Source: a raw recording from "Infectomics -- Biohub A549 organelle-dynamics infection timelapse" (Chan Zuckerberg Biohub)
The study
Live A549 human lung adenocarcinoma cells carrying a fluorescent reporter are filmed on the Mantis label-free and light-sheet microscope, uninfected or infected with Zika or dengue virus (MOI 5). The collection follows organelle dynamics during infection.

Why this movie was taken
It is one of 12 uninfected fields (wells B1, B4), with no virus or vehicle added, for comparison with infected wells. Top: fluorescence, green = G3BP1 (cytosolic; gathers in stress granules), magenta = mCherry viral infection sensor. From general knowledge, not the record, such sensors are ER-anchored and move into the nucleus once cut by viral protease. Bottom: label-free phase of the same field, one plane. 44 frames, 27.6 min apart, 4 to 23.8 h after the other wells were infected (taking the archive's time as the first frame); 0.183 µm per pixel. The fluorescence projection may not span the cells' depth; gamma is 0.7, contrast fixed, and the brightest parts can saturate. Bleaching, drift and focus are uncorrected. Fields of one well may overlap. The field was not chosen for its content and may be uneventful.

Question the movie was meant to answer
Without virus, how do G3BP1 distribution, sensor location and brightness, and cell shape and behaviour change, if at all, over about 20 h?

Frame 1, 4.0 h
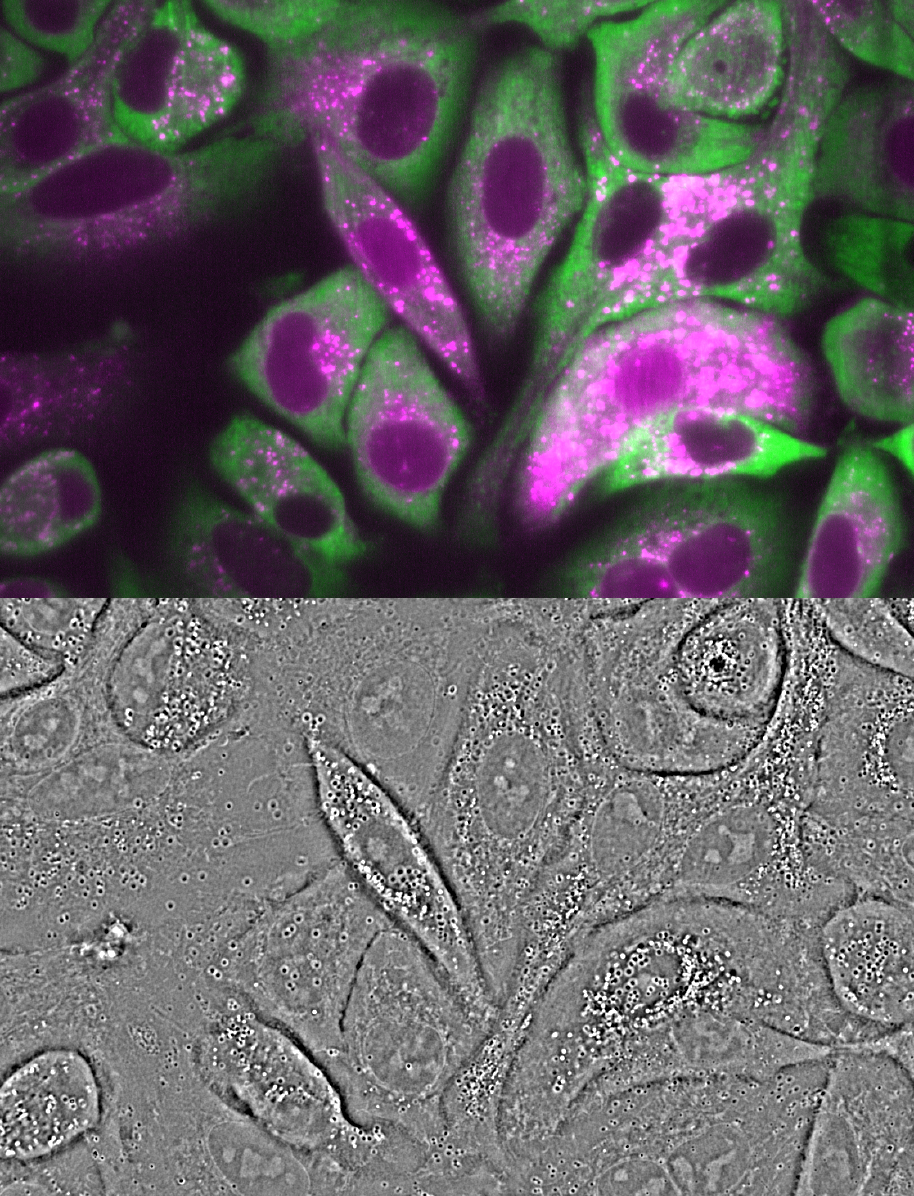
These are A549 cells, an alveolar type II-like lung cancer line, growing as an uneven monolayer without virus. G3BP1 is an RNA-binding protein. In other work, when stress blocks translation initiation, it condenses with stalled mRNAs into stress granules. The sensor is probably ER-anchored, with its mCherry part released to the nucleus by viral protease. This control asks how both reporters behave over 20 h with no protease present.

The cells look unstressed in this respect: G3BP1 is spread smoothly through the cytoplasm and excluded from nuclei, with no convincing granules. The sensor is less tidy. It gathers in perinuclear puncta, densest in a cell with two nuclear profiles and a large crescent-shaped neighbour. These are probably lysosomes or autophagic bodies, where mCherry resists degradation, though overexpressed aggregates are possible. Many nuclei also carry diffuse mCherry, but a typical nucleus has only about 0.7 times the signal of the cytoplasm around it, so most sensor stays outside. Unanchored fragments, uneven expression or out-of-focus cytoplasm could explain this; its mere presence cannot mean infection.

Phase shows intact nuclei with nucleoli and many refractile vesicles, possibly lipid droplets or lamellar body-like organelles. Most cells are spread, but one is a narrow, thick spindle, and a rounded cell sits nested against a neighbour, either overlapping it or engulfed. No cell is clearly in mitosis.

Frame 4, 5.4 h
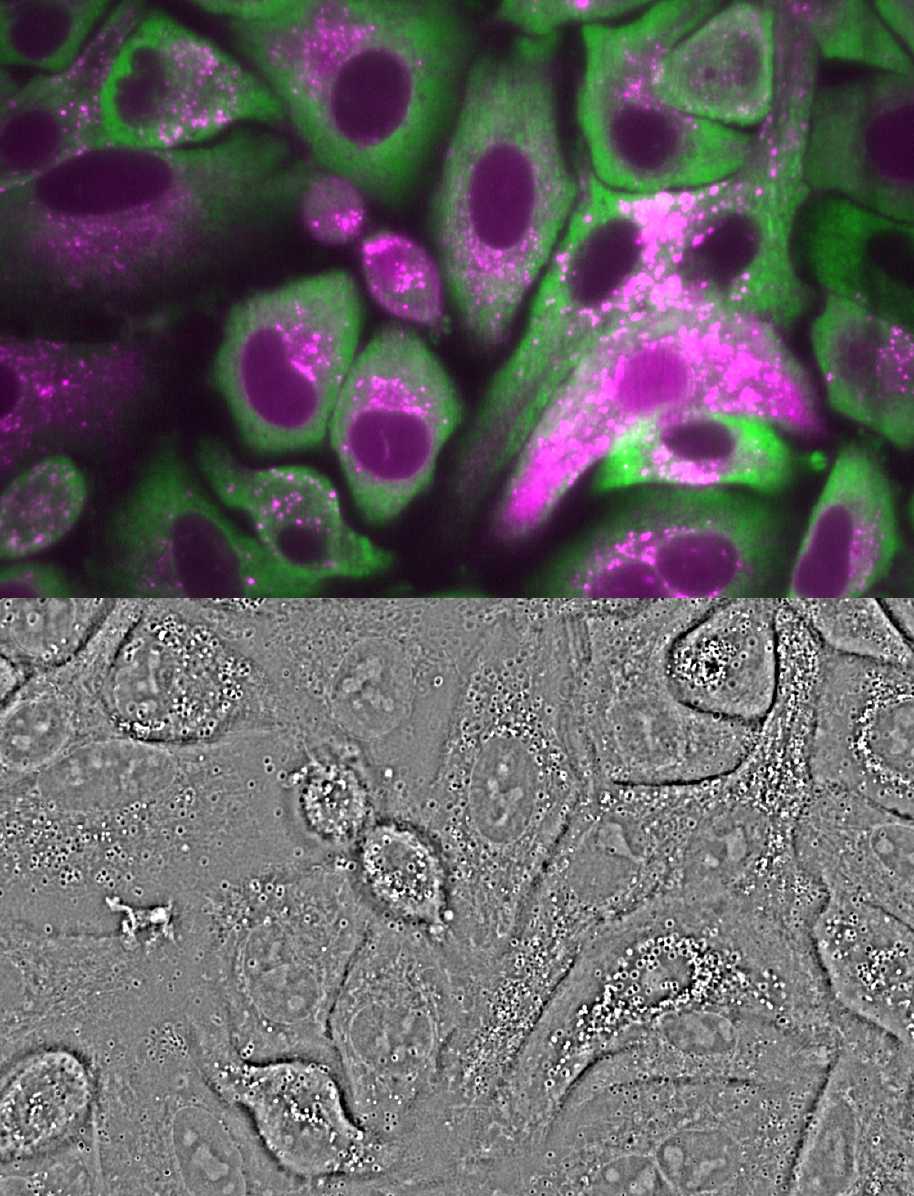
The spindle-shaped cell divides in this interval; its narrow, thick form at 4.0 h may have been preparation for mitosis or simply the way this cell adheres. By 4.5 h its nuclear mCherry has spread through the cell and a darker patch marks the middle, as expected when the nuclear envelope breaks down and condensed chromosomes exclude the protein. By 4.9 h it has rounded and pinched at the waist, probably through actomyosin ring contraction. At 5.4 h two compact daughters lie side by side, both with sensor puncta, so these organelles were shared out. Mitosis is thus a virus-free way to redistribute nuclear mCherry.

G3BP1 stays diffuse elsewhere, without clear granules. A thin mCherry line persists inside one nucleus, probably an envelope fold carrying ER-anchored sensor. The G3BP1-bright cell under the crescent-shaped one withdraws its pointed process, and a small G3BP1-positive body now lies nearby, possibly a remnant.

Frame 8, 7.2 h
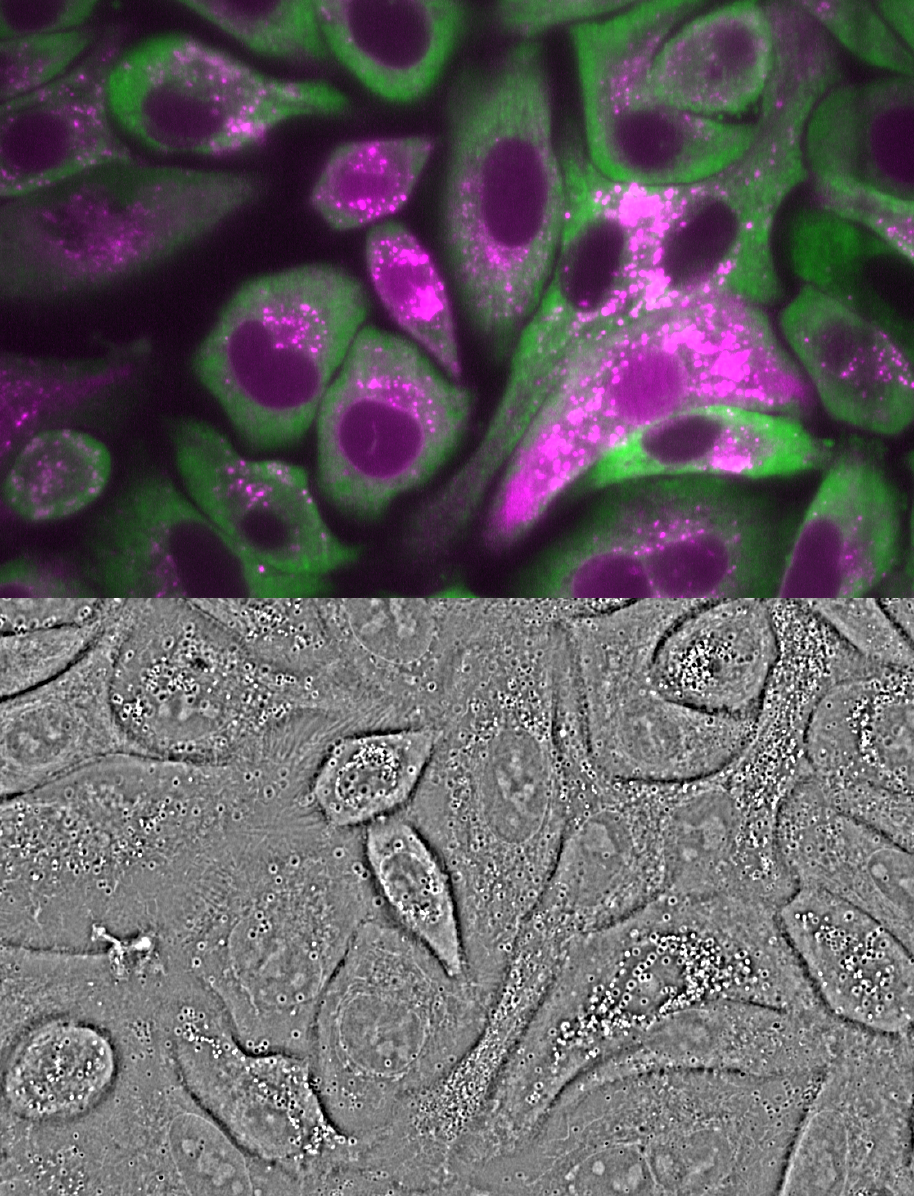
The division ends in two daughters re-entering interphase out of step. One grows a pointed process by 5.8 h while its sister stays rounded until about 6.3 h, then flattens and extends its own tip by 7.2 h, probably as adhesions re-form. Diffuse mCherry again fills a nuclear area in each, consistent with rebuilt envelopes and renewed nuclear import.

A second cell has probably just entered mitosis. The broad, flat cell with the elongated nucleus kept a sharp nuclear outline until 6.8 h; by 7.2 h it is gone in both channels, mCherry is diffuse through the centre and the edges have drawn in. Envelope breakdown fits best, though focus loss is possible until it rounds up.

The large cell above the daughters moves away, opening a gap. The G3BP1-bright cell re-extends its process to where the small body lay, so that body may have been reincorporated. G3BP1 remains diffuse, without clear stress granules.

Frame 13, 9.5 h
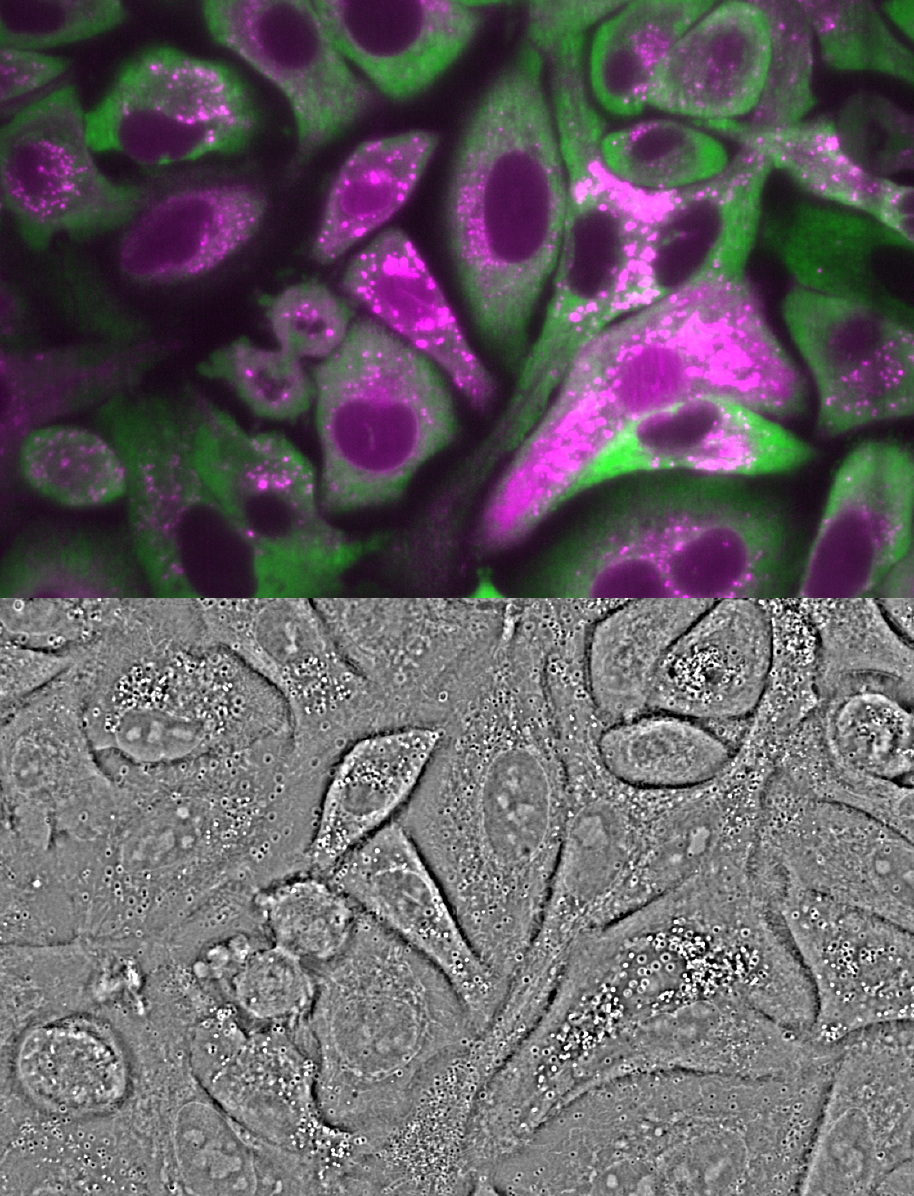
The monolayer is actively cycling: the suspected mitosis is confirmed, two more cells divide in full view, and two at the field edges probably do. The broad, flat cell has rounded and already split by 7.7 h, trailing thin retraction fibres; dark, bar-like chromosome masses lie in parallel in it and in the sister at the edge. By 8.1 h it flattens and regains a sharp, mCherry-containing nucleus, a rapid mitotic exit.

The cell with the indented nucleus keeps its envelope to 8.6 h, rounds with mCherry spread through it at 9.1 h, and has cleaved by 9.5 h. Each daughter shows a dark, chromosome-like patch, and one blebs on its outer side, probably where cortical contraction vents pressure during cytokinesis.

The host of the nested cell loses its nuclear outline by 8.6 h and splits by 9.1 h. The nested cell now sits beside one daughter, which favours overlap over engulfment, though release is possible. At the edges, one cell is a sphere without a nucleus at 8.6 h and a smaller angular cell at 9.1 h; another rounds around a chromosome-like mass at 9.5 h. G3BP1 forms no clear granules even in these dividing cells, and sensor puncta pass to daughters.

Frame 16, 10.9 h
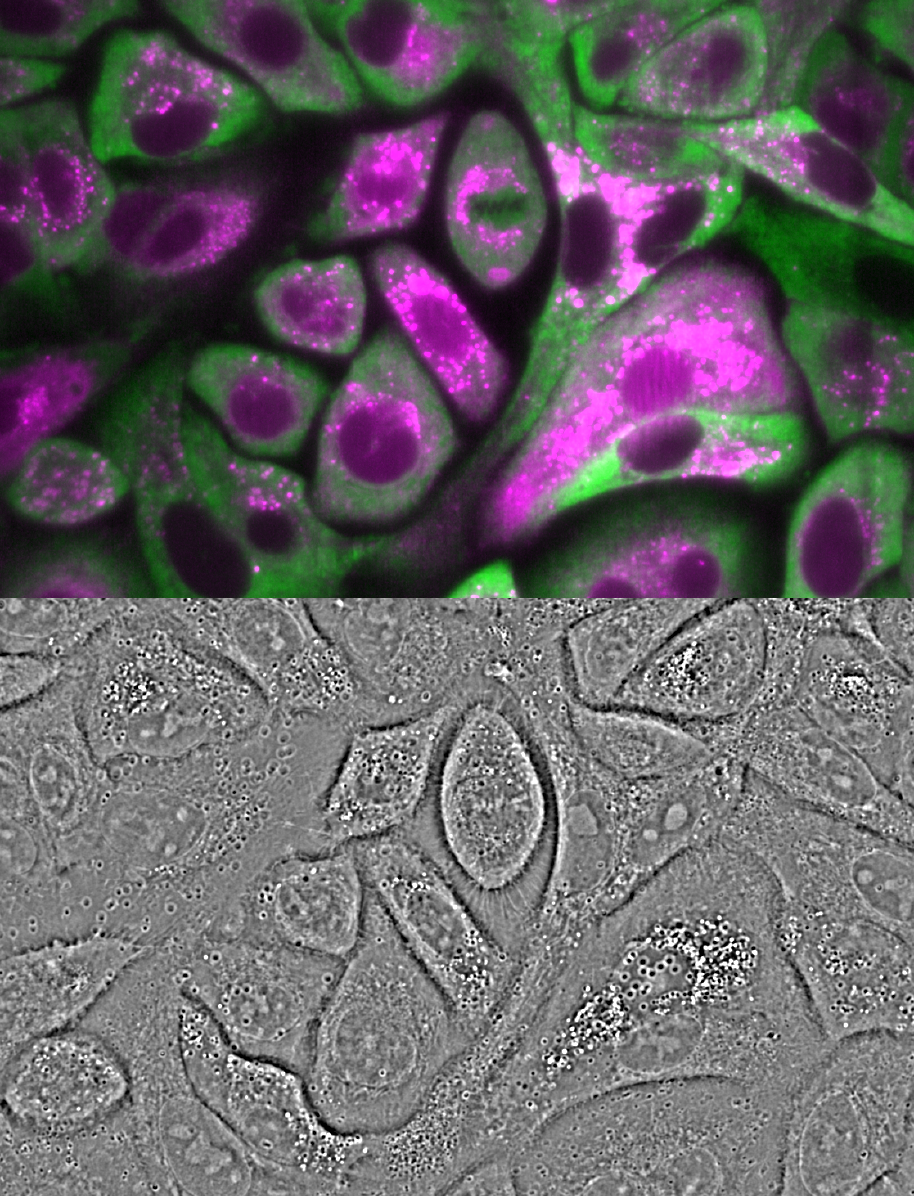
Another cell, the tall spindle-shaped one beside the two-nucleus cell, has gone from interphase to a metaphase-like state in under half an hour. Its large oval nucleus is still sharply outlined at 10.4 h. By 10.9 h the nucleus is gone and the cell has drawn in, leaving fine retraction fibres that probably hold it to its old footprint. A transverse band that largely excludes mCherry is probably the aligned chromosome plate, lying across the cell's long axis, so the spindle presumably runs lengthwise, as in other elongated cells. Sensor puncta flank the band, consistent with vesicles gathering around spindle poles, a placement that would help both daughters inherit them.

A cell cut by the top of the field probably divides too: it is a sphere with no nucleus at 10.0 h, and a flat cell with a nucleus and a tight puncta cluster by 10.4 h.

The indented-nucleus cell's daughters finish mitotic exit. Blebbing has ended and mCherry-filled nuclei are back by 10.0 h, and both cells then spread into angular shapes. The small lens-shaped cell beneath the nested cell also flattens. G3BP1 remains diffuse, including in the mitotic cell, so division without virus still gives no clear stress granules.

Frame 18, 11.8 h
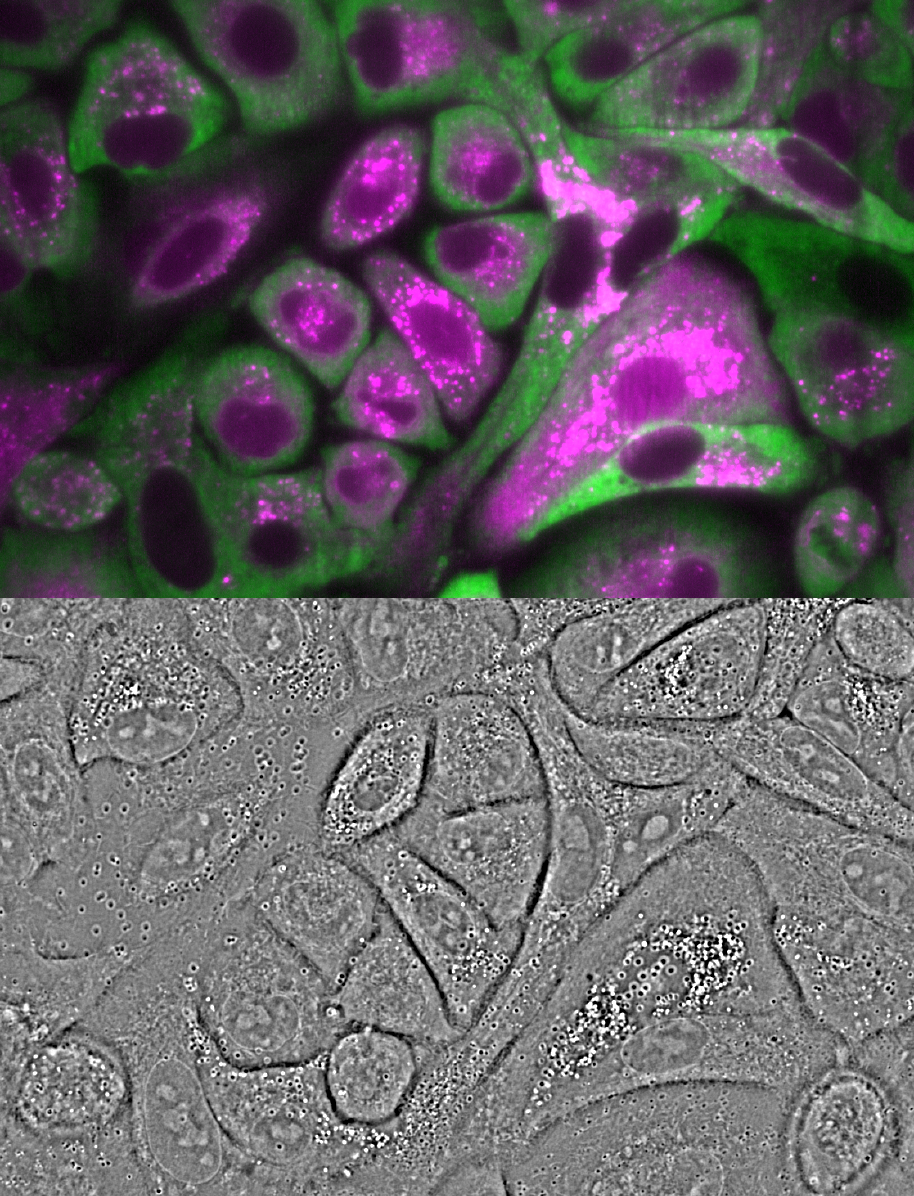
Mitosis is now moving quickly through this part of the monolayer. The cell with the aligned plate has cleaved across its long axis by 11.4 h, confirming a lengthwise spindle. In both daughters, sensor puncta lie mainly on the side of the dark chromosome mass facing away from the cleavage, so their polar placement at metaphase did deliver them to each cell. By 11.8 h both have flattened and their nuclear areas hold some diffuse mCherry, consistent with rebuilt envelopes.

The neighbouring cell with the large round nucleus goes from intact nucleus to two daughters in about 55 min. At 11.4 h it is a sphere with mCherry spread around a dark chromosomal patch; at 11.8 h one daughter is already spread and triangular while its sister remains rounded, another out-of-step exit.

The oval-nucleus cell near the crescent-shaped one keeps its envelope to 11.4 h and has rounded by 11.8 h. An oblique dark band crosses it, with puncta mostly to one side, so it has probably reached metaphase. G3BP1 still forms no clear granules.

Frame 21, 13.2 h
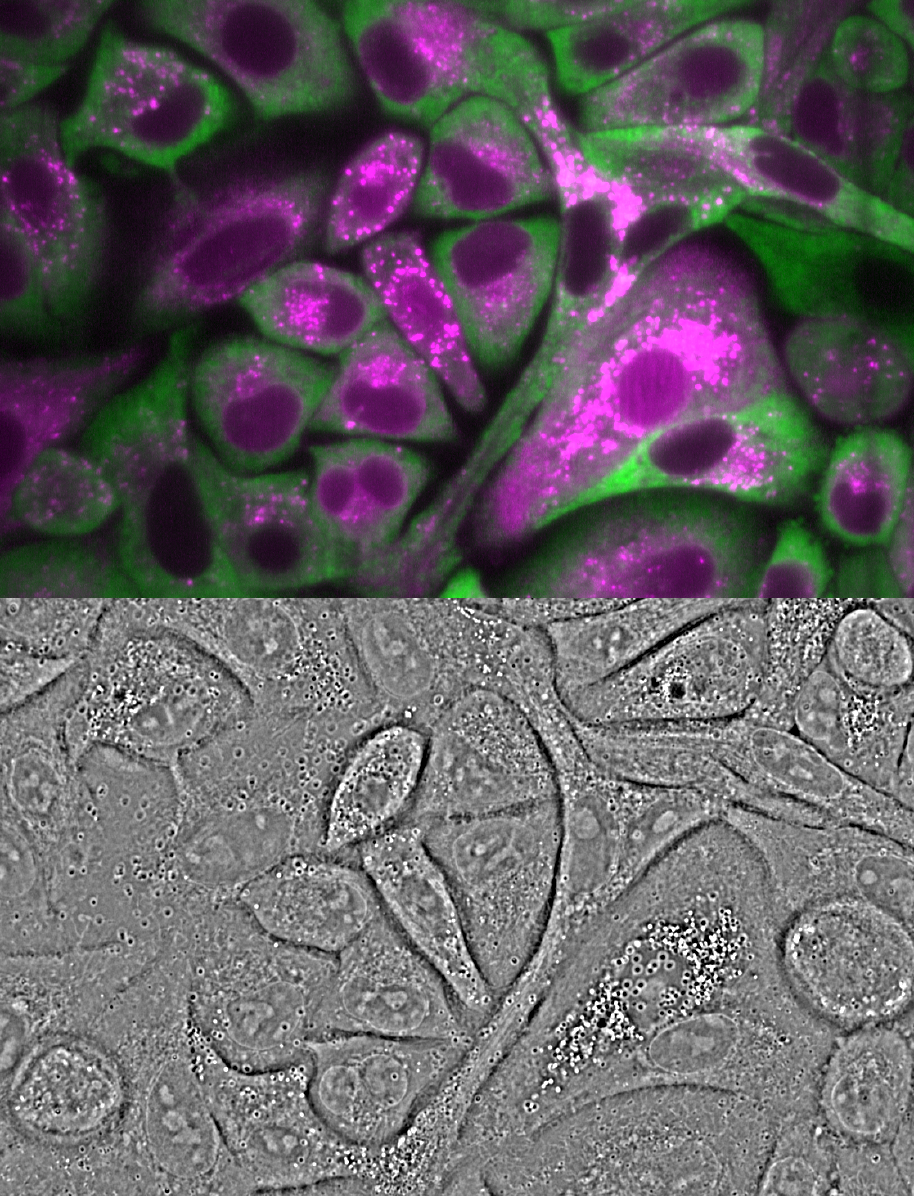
Cell division continues, and recent daughters rebuild their nuclei around their sensor puncta. The oval-nucleus cell, with its probable plate at 11.8 h, has already split by 12.3 h. mCherry-filled nuclei are back in its daughters by 12.7 h, though the one fully in view stays thick, with fine retraction fibres or small protrusions around its edge. Its nucleus is notched where the puncta cluster lies, and the plate cell's daughters and the triangular daughter show the same concave nuclei. The envelope has probably closed around chromosomes still curved about the former spindle pole, where these organelles gather.

The last rounded daughter of the large-round-nucleus cell flattens by 12.3 h with two nuclear lobes, and by 13.2 h these look almost like two round nuclei with puncta in the cleft. Since its triangular sister has its own nucleus, simple cytokinesis failure is unlikely. An extreme case of the same indentation or separate micronuclei-like masses after missegregation are both possible.

The puncta-bearing cell right of the crescent-shaped one keeps a faint nucleus at 12.7 h, then becomes a large sphere with diffuse mCherry at 13.2 h, probably mitotic entry. Two puncta-rich cells narrow but keep their nuclei. G3BP1 remains diffuse.

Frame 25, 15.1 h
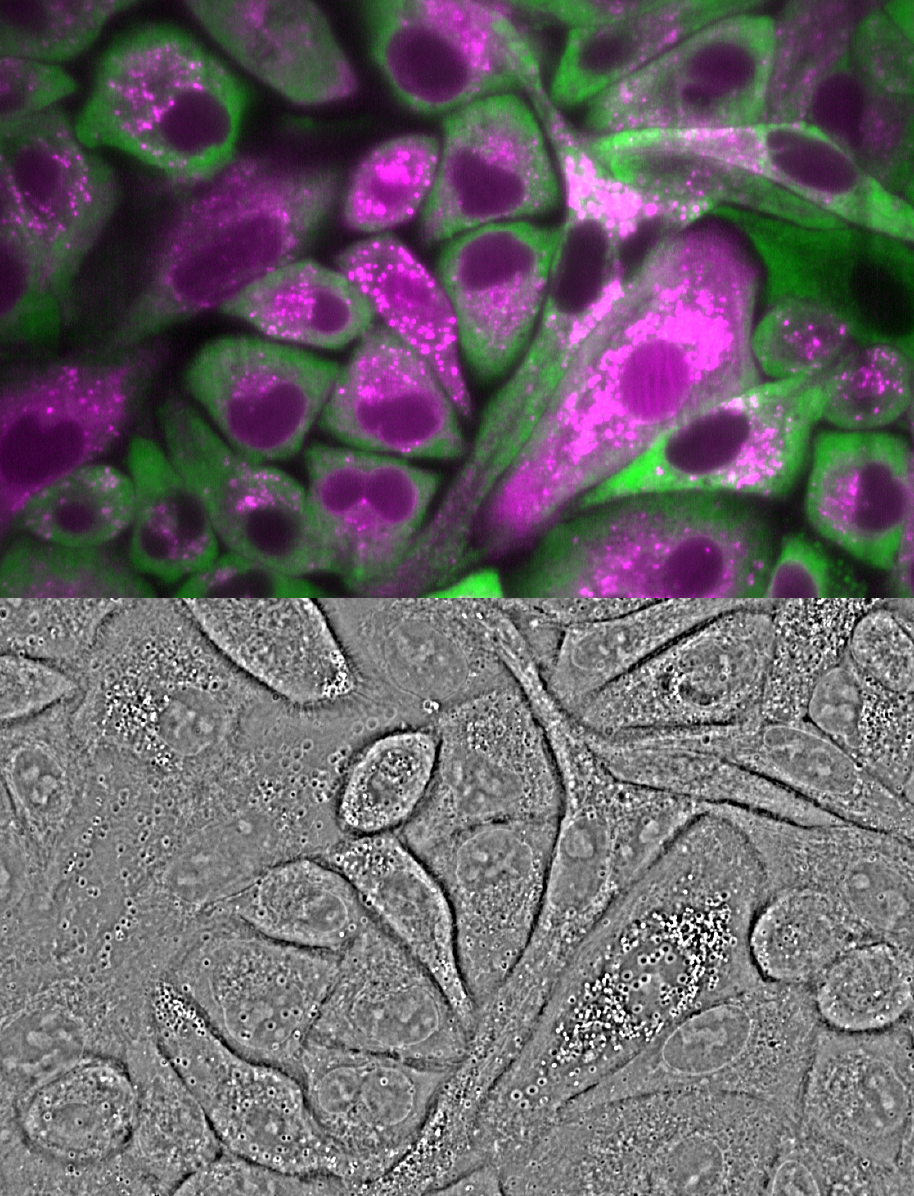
Cell division continues without virus, with one mitosis finishing, one running its whole course and another starting. The large sphere beside the crescent-shaped cell cleaves by 13.7 h, confirming mitosis. Both daughters inherit sensor puncta but remain rounded at 15.1 h, slower to respread than earlier pairs. The cell with the tall, dark nucleus at the lower left keeps its envelope to 14.1 h, rounds up without a nucleus at 14.6 h, and by 15.1 h has given way to at least one smaller, flattening daughter; the sister is probably beside it at the field edge. Near the top, a flat cell loses its nuclear outline only by 15.1 h, as mCherry mixes through it and its edges retract, probably entering mitosis.

The thick daughter with fringed edges finally flattens. The two nuclear lobes now abut, leaving a single lobed nucleus as likely as two separate ones. The narrowed puncta-rich cells keep their nuclei, and one broadens, so their shape change was not mitotic. G3BP1 forms no clear granules.

